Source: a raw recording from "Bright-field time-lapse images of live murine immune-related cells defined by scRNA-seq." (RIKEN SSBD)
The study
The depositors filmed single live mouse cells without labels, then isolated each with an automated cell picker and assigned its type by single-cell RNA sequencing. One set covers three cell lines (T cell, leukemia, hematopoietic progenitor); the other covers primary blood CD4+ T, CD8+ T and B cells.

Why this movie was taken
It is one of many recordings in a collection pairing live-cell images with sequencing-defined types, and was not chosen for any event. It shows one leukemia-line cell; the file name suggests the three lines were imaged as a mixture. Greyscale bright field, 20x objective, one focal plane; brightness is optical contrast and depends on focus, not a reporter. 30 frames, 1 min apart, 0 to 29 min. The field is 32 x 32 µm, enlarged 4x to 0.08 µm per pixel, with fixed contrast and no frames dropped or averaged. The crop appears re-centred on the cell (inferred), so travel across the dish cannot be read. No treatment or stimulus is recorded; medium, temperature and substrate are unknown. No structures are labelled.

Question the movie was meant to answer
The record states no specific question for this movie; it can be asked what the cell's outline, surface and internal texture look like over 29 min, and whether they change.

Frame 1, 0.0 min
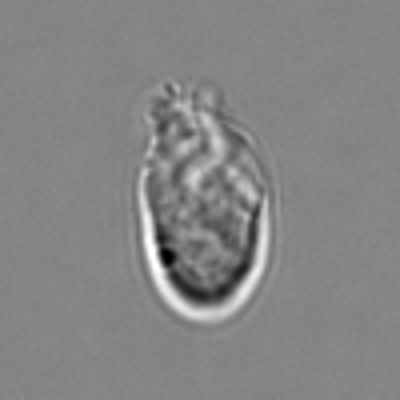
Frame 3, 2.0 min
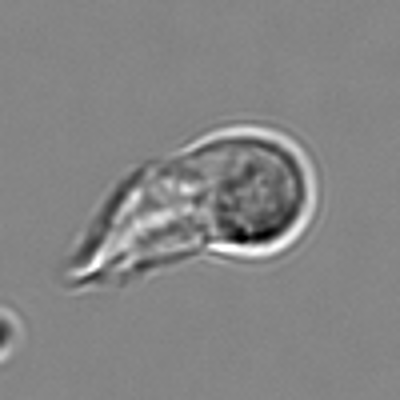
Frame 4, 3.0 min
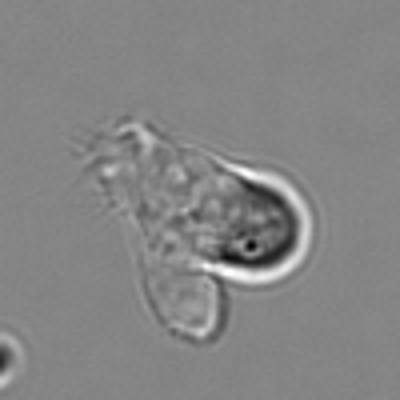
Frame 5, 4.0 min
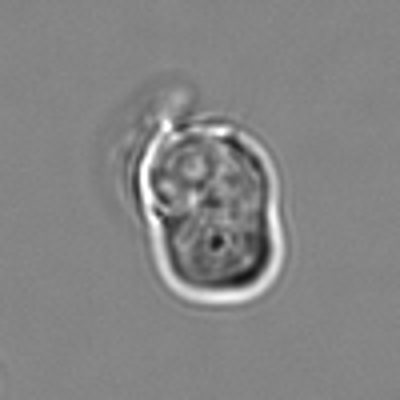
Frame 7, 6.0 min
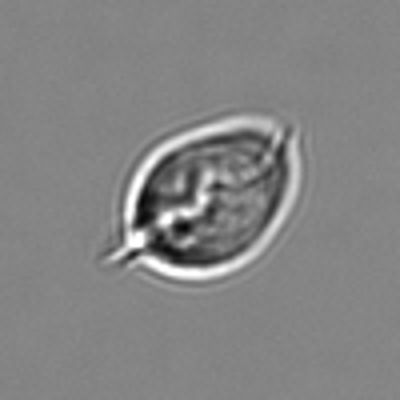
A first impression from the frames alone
The ragged, protrusive end keeps returning to the same direction, despite shape cycling that looks random. Seen: the knobs, veils, sheets or stalk point into one roughly 90° sector of the field in most frames (0, 1, 3, 4, 5, 7, 8, 11-16, 21-23, 27-29 min). The clear departures are 2, 6, 17-20, 25 and 26 min, and the direction is regained after each cluster. The notes treat each protrusion as a separate event with unproven polarity. Inference: a lasting polarity axis, a persistent migration direction, or an external bias (flow, gradient, substrate texture, stage tilt) may survive repeated rounding. Known: migrating leukocytes can keep a polarity memory through pauses. The smooth dome sits on other sides at 17-19 min, so a fixed optical asymmetry is not an easy explanation.

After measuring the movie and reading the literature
Crawling leukemia cell keeps, turns, then regains direction
In one of four mouse leukemia cells examined, the ragged end pointed roughly up and left for most of 16 minutes, swung round, and then pointed that way again in most later frames; this looks like ordinary crawling-cell persistence, and a special memory is not shown.

Limits first: this is one cell and one return. It was scored by eye without blinding, the uncropped field is missing, and neither cause nor mechanism was tested.

The cell has a ragged, veiled or spiked end opposite a smooth dome. Does the ragged end keep the same direction? Partly. By hand it points on average up and left (138°, R 0.60), with 19 of 27 frames in 90-180°. The automatic halo measure gives 114° and R 0.49, but only 13 of 30 frames in that sector. Against random walks made of the cell's own turns, clustering is marginal to moderate: p = 0.031 and 0.057 for R, 0.014 and 0.05 when the best 90° sector is found freely.

Most of the effect is one long run, 0-16 min (R 0.83). The axis then swings to about 258° at 17-20 min, and from 21 min averages 129° again, with departures at 25 and 26 min. A return that good arises in about 4% of walks by either measure.

A dark granule shows that the swing was a real turn: it lies opposite the front in 12 of 14 frames before the swing and 4 of 4 during it. Afterwards it does so in only 3 of 7, and in 4 of 7 lies on the front side. The old heading came back without the old internal layout, although a loosely held vesicle would mean little.

Does the cell travel towards its ragged end? Unresolved. Relative to a debris particle, 5 of 10 one-minute steps agree with the preceding front and 7 of 9 with the following one; the particle may itself move. Calling the ragged end the leading edge is therefore inference.

The return is seen in 0 of 5 other movies. One leukemia cell holds its front, turns and stays away; another points mostly right; a third is scattered; the T and progenitor cells have no scorable front. A bias shared across plates is unlikely; a local one is untested. The debris halo argues against a faint upper-left optical sector and against crop rotation from 18 to 28 min. Nothing was averaged or projected, but minute sampling and one focal plane can hide turns.

The nearest known result is that amoeboid cells place new pseudopods near old ones along a remembered front-rear axis (PMC7465517); neutrophils also make U-turns and sometimes revert (PMC8595366). The record reports none of this, and no source paper was found. I judge ordinary polarity persistence with one turn about 75% likely; memory through the turn is not excluded, but not shown.

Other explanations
1. Internal directional memory that survives the turn and rounding (about 10%). For: post-swing mean equals the pre-swing mean by hand (129°), return P about 0.04 by both measures. Against: one event in one cell; 8-9 correlated frames; no return in plate15_3; the granule did not regain its old side (4 of 7 late frames on the front half). A free vesicle would make that last point uninformative.
2. External bias: flow, gradient, tilt, substrate (about 7%). For: plate15_3 also starts upper left; a return is what a bias would give. Against: plate15_3 turns away, plate2_77 averages -31°, plate10_59 is scattered. These are other plates, so a bias local to this well is untested.
3. Optical asymmetry or crop rotation (about 3%). Against: the ragged end points to many sides; debris halo strong at 135° (39-51 grey levels where visible), weak at 0°, 180° and 225° (about 7-18), with the same pattern in six frames from 18 to 28 min. Rotation before 18 min is untested.
4. Cell rolling in suspension or out of plane (about 5%). For: late granule change and single-plane imaging. Against: granule tied to the rear in 16 of 18 frames to 20 min.
Cross-cutting caveat: the single-spike frames (for example 7, 8 and 26 min) could be trailing tails rather than fronts; travel does not settle this.

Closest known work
Nearest: PMC7465517 (opened, passages), a review of amoeboid cells: new pseudopods arise near earlier ones; a long-term memory (about the last 11 pseudopods) stores a front-rear axis. Same: protrusions recur at one end. Differs: mainly Dictyostelium, densely sampled. Left as new: only one example in a mouse leukemia cell, with an unproven return after a full swing.
PMC2668753 (opened, passages): Dictyostelium without cues, persistence time about 3.4 min; de novo pseudopods in nearly random directions interrupt runs. Differs: species; the passages read describe no return to an old heading.
PMC8595366 (opened, passages): HL60 cells; polarized neutrophils often make U-turns, 7% revert after a transient stimulus; cites Prentice-Mott 2016 on directional memory (not opened; not found). Differs: stimulated, in channels.
PMC9763939 (opened, passages): human B-cell leukemia/lymphoma lines; polarized shapes, vesicles in the uropod, some lines protruding around one spot. Differs: confined.
PMC13503823 (opened, passages): endo-lysosomes at the uropod of migrating T cells; our granule's identity is unknown.
PMC2808253 (opened, passages): T leukemia line with microtubule-dependent polarity and persistence. Differs: chemokine and ICAM-1.

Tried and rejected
Independent-frame p < 0.001: rejected, frames are correlated. Automatic halo angles in round cells: low amplitudes, direction set by optics or, in plate10_59, possibly a neighbouring blob, so not used as polarity. Automatic granule detection failed in many frames; replaced by hand-seeded minima. First debris search returned background in debris-free frames; replaced by template matching. Travel as support for a leading edge: my first report leaned on selected intervals; the step-by-step test is inconclusive, so that support is withdrawn. Processing as the cause: frames are single-plane, not averaged, projected or dropped (record); enlargement and contrast cannot choose a direction. Re-centring removes travel and a one-plane view can hide out-of-plane protrusions; one frame per minute can miss reversals, and the 29 min excerpt makes one return look like a rule.

